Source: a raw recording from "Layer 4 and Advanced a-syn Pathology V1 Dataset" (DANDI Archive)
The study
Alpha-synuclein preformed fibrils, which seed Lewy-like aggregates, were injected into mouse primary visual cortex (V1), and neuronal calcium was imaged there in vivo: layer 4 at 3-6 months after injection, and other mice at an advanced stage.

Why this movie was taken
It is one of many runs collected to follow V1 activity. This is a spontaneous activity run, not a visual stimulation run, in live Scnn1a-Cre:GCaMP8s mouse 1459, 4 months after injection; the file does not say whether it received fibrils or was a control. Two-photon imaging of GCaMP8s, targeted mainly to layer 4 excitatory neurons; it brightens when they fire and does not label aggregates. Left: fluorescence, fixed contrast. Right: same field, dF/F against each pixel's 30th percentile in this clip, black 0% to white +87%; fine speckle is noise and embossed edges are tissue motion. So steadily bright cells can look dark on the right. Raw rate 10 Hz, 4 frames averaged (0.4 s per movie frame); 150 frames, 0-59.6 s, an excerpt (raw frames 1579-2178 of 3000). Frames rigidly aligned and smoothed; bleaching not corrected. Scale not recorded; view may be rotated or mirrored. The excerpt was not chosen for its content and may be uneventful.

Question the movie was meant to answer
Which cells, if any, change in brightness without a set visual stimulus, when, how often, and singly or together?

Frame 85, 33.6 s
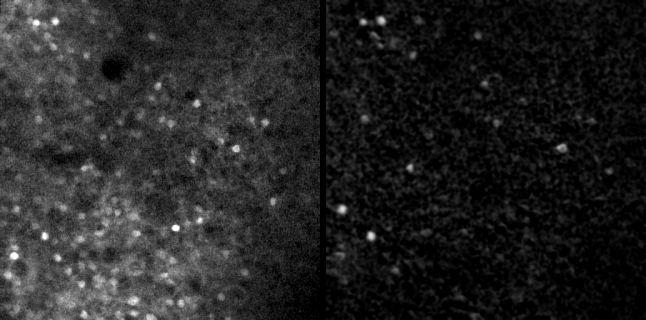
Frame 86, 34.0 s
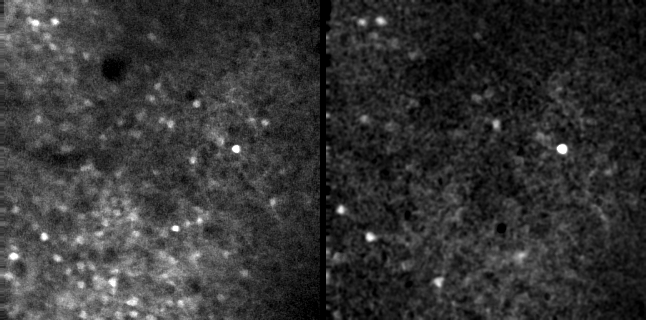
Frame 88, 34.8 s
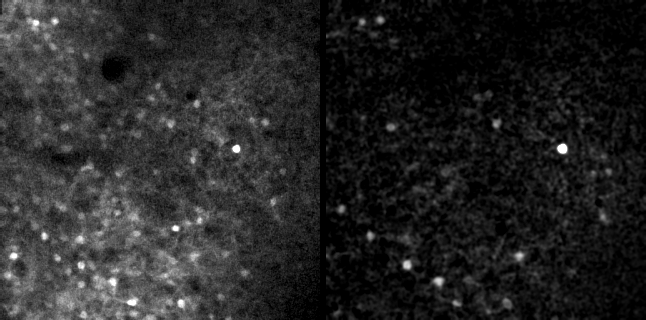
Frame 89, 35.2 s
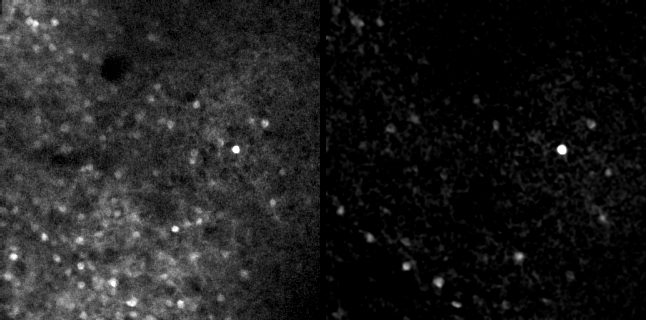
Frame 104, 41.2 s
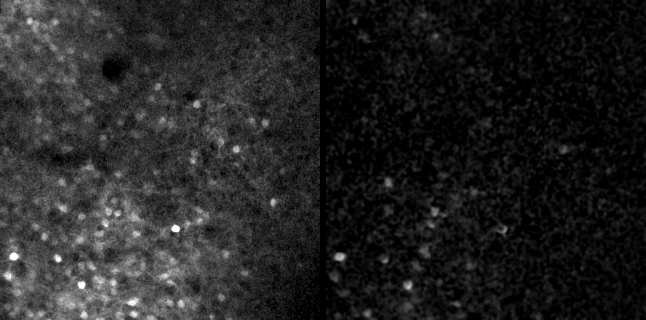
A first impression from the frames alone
The same sparse-region neuron is active at both sideways tissue shifts. Seen: this neuron rises at 33.6-34.0 s and again from 49.2 s, the two clearest sideways displacements, and is moderately raised at 56.8 s. It shows no strong bout at the 25.2 s lift. It stays evenly filled for about 3 s after 34.0 s, even once most of the shift had reversed. Established: movement and arousal affect V1 neurons unevenly. Inference: it could be a movement- or arousal-coupled cell, with an onset at or just before visible motion. With two clear events, coincidence or a focus change that favours this cell remains possible.

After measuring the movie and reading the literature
One V1 neuron fires around two brain movements
In a one-minute recording from mouse visual cortex, one neuron's two strongest bouts fell around the only two large sideways movements of the tissue, but it ignored 15 of 17 smaller movements and also fired at rest, so this is at most an ordinary link to movement or arousal that two events and no behavioural record cannot prove.

In awake mice, movement and arousal change visual cortex unevenly from cell to cell. The question was whether one layer 4 neuron behaves so, or only looks so because tissue moves. What would settle it, behaviour, unaveraged frames and a focus stack, is not available.

The observation stands. The movie has two large sideways shifts of about 3 px, and the cell's two largest bouts fall at both, 2 of 2. It is moderately raised at 56.8 s and flat at 25.2 s. It outlasts the large part of the first shift.

The general claim, that it follows movement, fares worse. Of 17 smaller steps, 2 are followed by a rise, fewer than in quiet periods. Of its five larger peaks, two come with no step. Outside the two events its correlation with shift is 0.23. After allowing for choosing it among 196 regions, its paired rise has p=0.083. What keeps a link with large shifts likely is company: 8 of 196 regions have their two biggest peaks at both, against 3.5 or fewer in 95% of time-shifted controls. Two of these follow the cell at r=0.89.

The lead before motion is not secure. It appears in one of two bouts and one of three co-active cells. At that frame the whole field is in place, yet one vessel patch is already distorted, and each frame averages 0.4 s.

Focus was tested twice. Background with cells masked changes with the events and tracks the cell at r=0.78, which may be focus or active neuropil. Three vessel shadows, little affected by firing, hold their contrast and do not track the cell. A lasting focus change is therefore unlikely, though frames 86-87 may be partly affected.

Around the first shift about 10% of regions fell, more than usual; at the second they did not. In other spontaneous movies, 0 of 4 showed a clear paired rise and 2 of 4 an unusual fall. The cell itself cannot be followed; fields differ.

Best inference, about 60%: real calcium bouts in this cell and a few others around movement or arousal. Coincidence, about 27%, is the main rival. Cause, mechanism and any fibril effect are untested. Pakan and colleagues already measured minority increases and decreases of V1 excitatory cells with running, with layer 4 similar to layer 2/3. No paper for this dataset was found. The finding is real but ordinary.

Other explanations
1) Coincidence: about 27%. For: only two large events; bouts at 43.2 and 56.8 s without a step; 2 of 17 small steps; r with dx 0.23 outside the two events and 0.08 in the first 32 s; p=0.083 after selection. Against: 8 of 196 ROIs share both times; no other same-lag window pair gives so large a paired rise (post hoc). 
2) Focus change makes most of it: about 10%. For: background with ROIs masked changes (match -8 MAD at frame 87, slightly until about 40 s), and that mode tracks the cell at r=0.78 on frames not used to define it; a second, transient mode at 0.84; co-risers jump by 18-22 SD exactly at frame 86. One vessel patch match is -2.8 SD at frames 88-92. Against: vessel contrast steady; a linear model of these modes gives about 0.3 against 0.9 in frames 88-91 and at most 0.42 against 0.68 in bout 2; it overshoots at 86-87 (1.5 against 0.9); bout at 43.2 s with the modes near zero. The background mode may be active neuropil. Some focus contribution at frames 86-87 remains possible. 
3) Lateral motion, display or duplicated frames alone: about 3%. No repeated frames; spot stays centred; ring rises at most 0.19. Most near neighbours change little, but two reach 0.20-0.25 and one 0.35 at frames 86-87.

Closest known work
Nearest, opened: PMC5030095 (Pakan 2016). Two-photon GCaMP6f in mouse V1; in darkness 28% of layer 2/3 excitatory neurons were locomotion responsive and 10% decreased; layer 4 did not differ significantly. Same: a minority of V1 excitatory cells up, a minority down with movement. Differs: measured running, many bouts and mice, not a fibril study. Nothing is left as new beyond one more, unproven, example in a fibril-study mouse of unknown treatment. 
PMC5883328 (passages): V1 voltage first depolarises then hyperpolarises with arousal; not single cells. PMC8643497 (passages): striatal fibrils, somatosensory layer 2/3, larger whisking-linked activity, with measured whisking and controls. PMC7318612 (passages): axial motion in running mice gives false signals in V1 synapses; the artefact warning. PMC7427318 (not opened, abstract): arousal in retinal boutons. PMC10620084 (not opened, abstract): spontaneous movement in macaque visual cortex.

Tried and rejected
Responds at every movement: rejected (2 of 17 smaller steps, below the 30% of quiet frames). Speed or total displacement: weak (r 0.16-0.34, p 0.10-0.19); rightward shift gives r 0.53 raw, 0.62 smoothed, but this comes from the two events. Consistent lead: rejected (cross-correlation broad, best at 0 to +0.8 s; 1 of 3 cells). Repeat of the population fall: rejected (4.6% at event 2, within null; the 20 most silenced cells change by -0.06). Following the cell in other runs: fields differ. Lasting focus change by vessel shadows: not found.
Processing: averaging 4 raw frames blurs onset by up to 0.4 s and could hide motion starting within frame 85; whole-pixel rigid alignment leaves residuals under about 0.5 px and no axial correction; clipping hides bout 1's peak; the 30th-percentile baseline scales amplitude but does not create the left-panel bouts; the 60 s excerpt supplies only two large shifts and could make a chance pairing look like a rule.

